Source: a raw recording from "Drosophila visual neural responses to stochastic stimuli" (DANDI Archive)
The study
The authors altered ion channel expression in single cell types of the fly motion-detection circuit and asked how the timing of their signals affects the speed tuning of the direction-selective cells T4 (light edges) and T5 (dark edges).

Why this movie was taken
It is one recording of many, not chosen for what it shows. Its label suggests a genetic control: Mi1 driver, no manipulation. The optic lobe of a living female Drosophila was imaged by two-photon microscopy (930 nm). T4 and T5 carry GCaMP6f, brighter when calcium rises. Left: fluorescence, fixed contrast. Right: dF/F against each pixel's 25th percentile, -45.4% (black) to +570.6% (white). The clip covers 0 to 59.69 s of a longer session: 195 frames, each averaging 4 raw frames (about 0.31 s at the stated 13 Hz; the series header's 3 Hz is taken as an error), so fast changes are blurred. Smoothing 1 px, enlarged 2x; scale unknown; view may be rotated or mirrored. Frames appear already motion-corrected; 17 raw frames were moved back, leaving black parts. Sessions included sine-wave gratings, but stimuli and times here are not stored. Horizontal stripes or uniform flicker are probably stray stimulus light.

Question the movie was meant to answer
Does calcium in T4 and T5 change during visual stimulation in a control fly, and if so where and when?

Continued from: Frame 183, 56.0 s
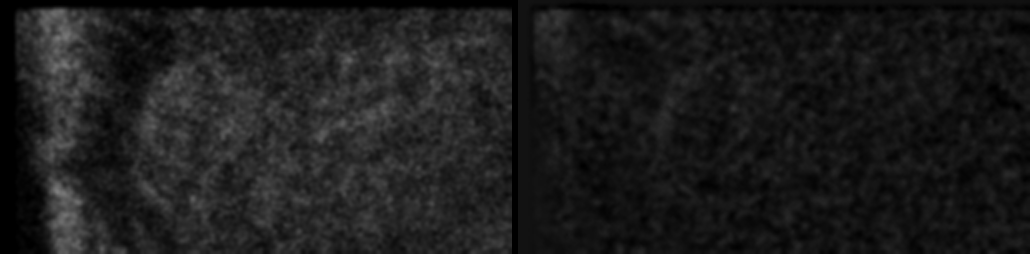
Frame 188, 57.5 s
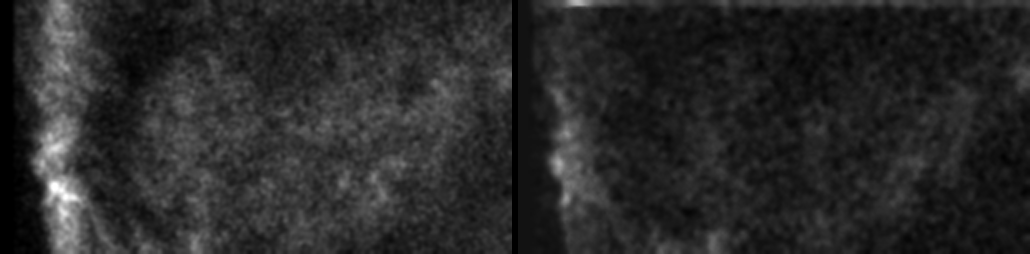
T4/T5 cells begin a fifth response, with the compact band strongly active while the terminals are only weakly so. The gap-facing arc of 56.0 s is gone by 56.3 s and the band's slight rise by 56.6 s, so neither was a clear onset, although a faint patch of terminals toward the gap stays slightly raised from 56.3 to 57.2 s. At 57.2 s calcium rises along most of the band, by about 30%, and by 57.5 s it is concentrated around the constriction at about 90%, with intense spots and short branches. The tissue moves very little, so this is probably dendritic calcium in neighbouring retinotopic columns.

In the neuropil, calcium rises only faintly, in small spots where it leaves the view at 57.2 s and along an oblique far strip by 57.5 s. This resembles the start of the first response, when the constriction end of the band and a far patch brightened at 8.3 s before any strong front appeared, and the band at 33.2 s. The same stimulus has probably returned. The strong band signal with weak terminals suggests that many of the matching terminals lie out of view, or that the stimulus drives the dendrites in view without strongly recruiting their outputs.

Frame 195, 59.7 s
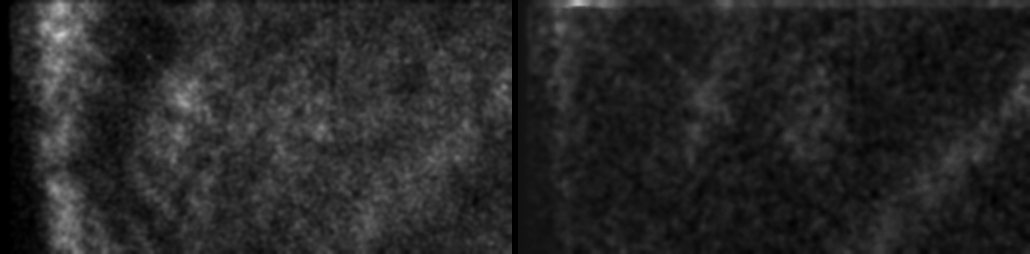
T4/T5 cells carry their weaker fifth response along the compact band and inward across scattered groups of terminals. In the band, calcium peaks at the constriction end at 57.8 s, at about 90%, fades there by 58.5 s, and climbs at the opposite end to about 75% by 59.4 s. A thin neurite in the gap is clearest at 58.2 s, probably an axon or connecting process. Over the same period the far strip strengthens, a middle cluster appears by 58.5 s and puncta near the gap by 59.1 s, while the far strip remains active.

This is the sequence of 8.3 to 10.5 s again: travel along the band from the constriction end, far, middle and near terminals in turn, and largely the same places active. The repeat makes a spontaneous origin unlikely and fits a recurring stimulus. Because calcium travels along the band, the motion probably has a component along the band's axis, unlike that of the strong sweeps, and would drive the terminals in this plane only weakly; several subtypes may also respond at once, and GCaMP6f decay adds to the overlap.

T4 dendrites of all four subtypes are known to share one layer, so the band could respond to any direction. By 59.7 s the puncta have dimmed, but the far strip stays slightly raised, so the clip ends before full rest.

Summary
T4 and T5 compare differently timed inputs on their dendrites. From other work, four direction subtypes then send calcium-driven output to four retinotopic lobula plate layers (PMC5582866). Here the population alternated between low resting calcium and bouts of activity. Four strong sweeps crossed the terminals, each as one oblique front advancing at a nearly steady rate for about 2 to 3 s: outward from the gap at 11.4–14.2 and 23.4–26.5 s, and inward toward it at 33.2–36 and 45.5–48.3 s. Sweeps in the same direction used much the same terminals; opposite sweeps used two adjacent curved rows with little overlap. The compact band, probably dendritic, rose several-fold in the first and third sweeps as the front lay on the gap-facing side, and stayed quiet in the second and fourth. Weaker responses, with calcium travelling along the band, came at 8.0–11.1, about 33.2–34.8 and 57.2–59.7 s, and a slow, weak one at about 28–33 s. In the strong sweeps calcium usually fell within about a second, without visible rebound.

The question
Yes: calcium in T4 and T5 terminals rises several-fold, in fronts that travel across the neuropil, and rises in the band in some bouts. The 11.4, 12.6, 24.6, 34.8, 46.2 and 47.4 s frames show fronts at different positions; 14.5 and 22.2 s show rest; 59.7 s shows the weak scattered kind, and 29.8 s a weak band response. Stimulus times are not stored, but other control flies show sweeps in the same directions at nearly the same times (all four flies for the first, third and fourth sweeps, two clearly for the second), so the activity is very probably driven by a shared visual stimulus. The steady travel fits a moving edge or bar crossing retinotopic columns. T4 cannot be separated from T5 at the terminals, and speed tuning cannot be assessed.

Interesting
Direction of travel and choice of terminals change together. The two outward sweeps activate one curved row of terminals and the two inward sweeps the row beside it, as expected of opposite direction subtypes in neighbouring layers. Confidence is fairly high for the pattern, moderate for the layer identity, because movement in depth is not measured. Stimulus-locked volumetric imaging with subtype-specific drivers would test it.

The band responds in alternate sweeps, whichever way they travel. Light and dark edges shown in turn would explain this, if the band holds dendrites of only T4 (in the medulla) or only T5 (in the lobula). Confidence is moderate for the polarity idea, since contrast is not recorded; a logged stimulus or a T4-only driver would settle it.

Small events appear between sweeps: a spot peaking at 38.5 s and a thin streak near 41.2 s, in both fluorescence and dF/F, and a band rise that drifts slowly from 28 to 33 s. They could be spontaneous or responses to weak or local motion. Confidence is low; recording in darkness with a structural reference label would test it.

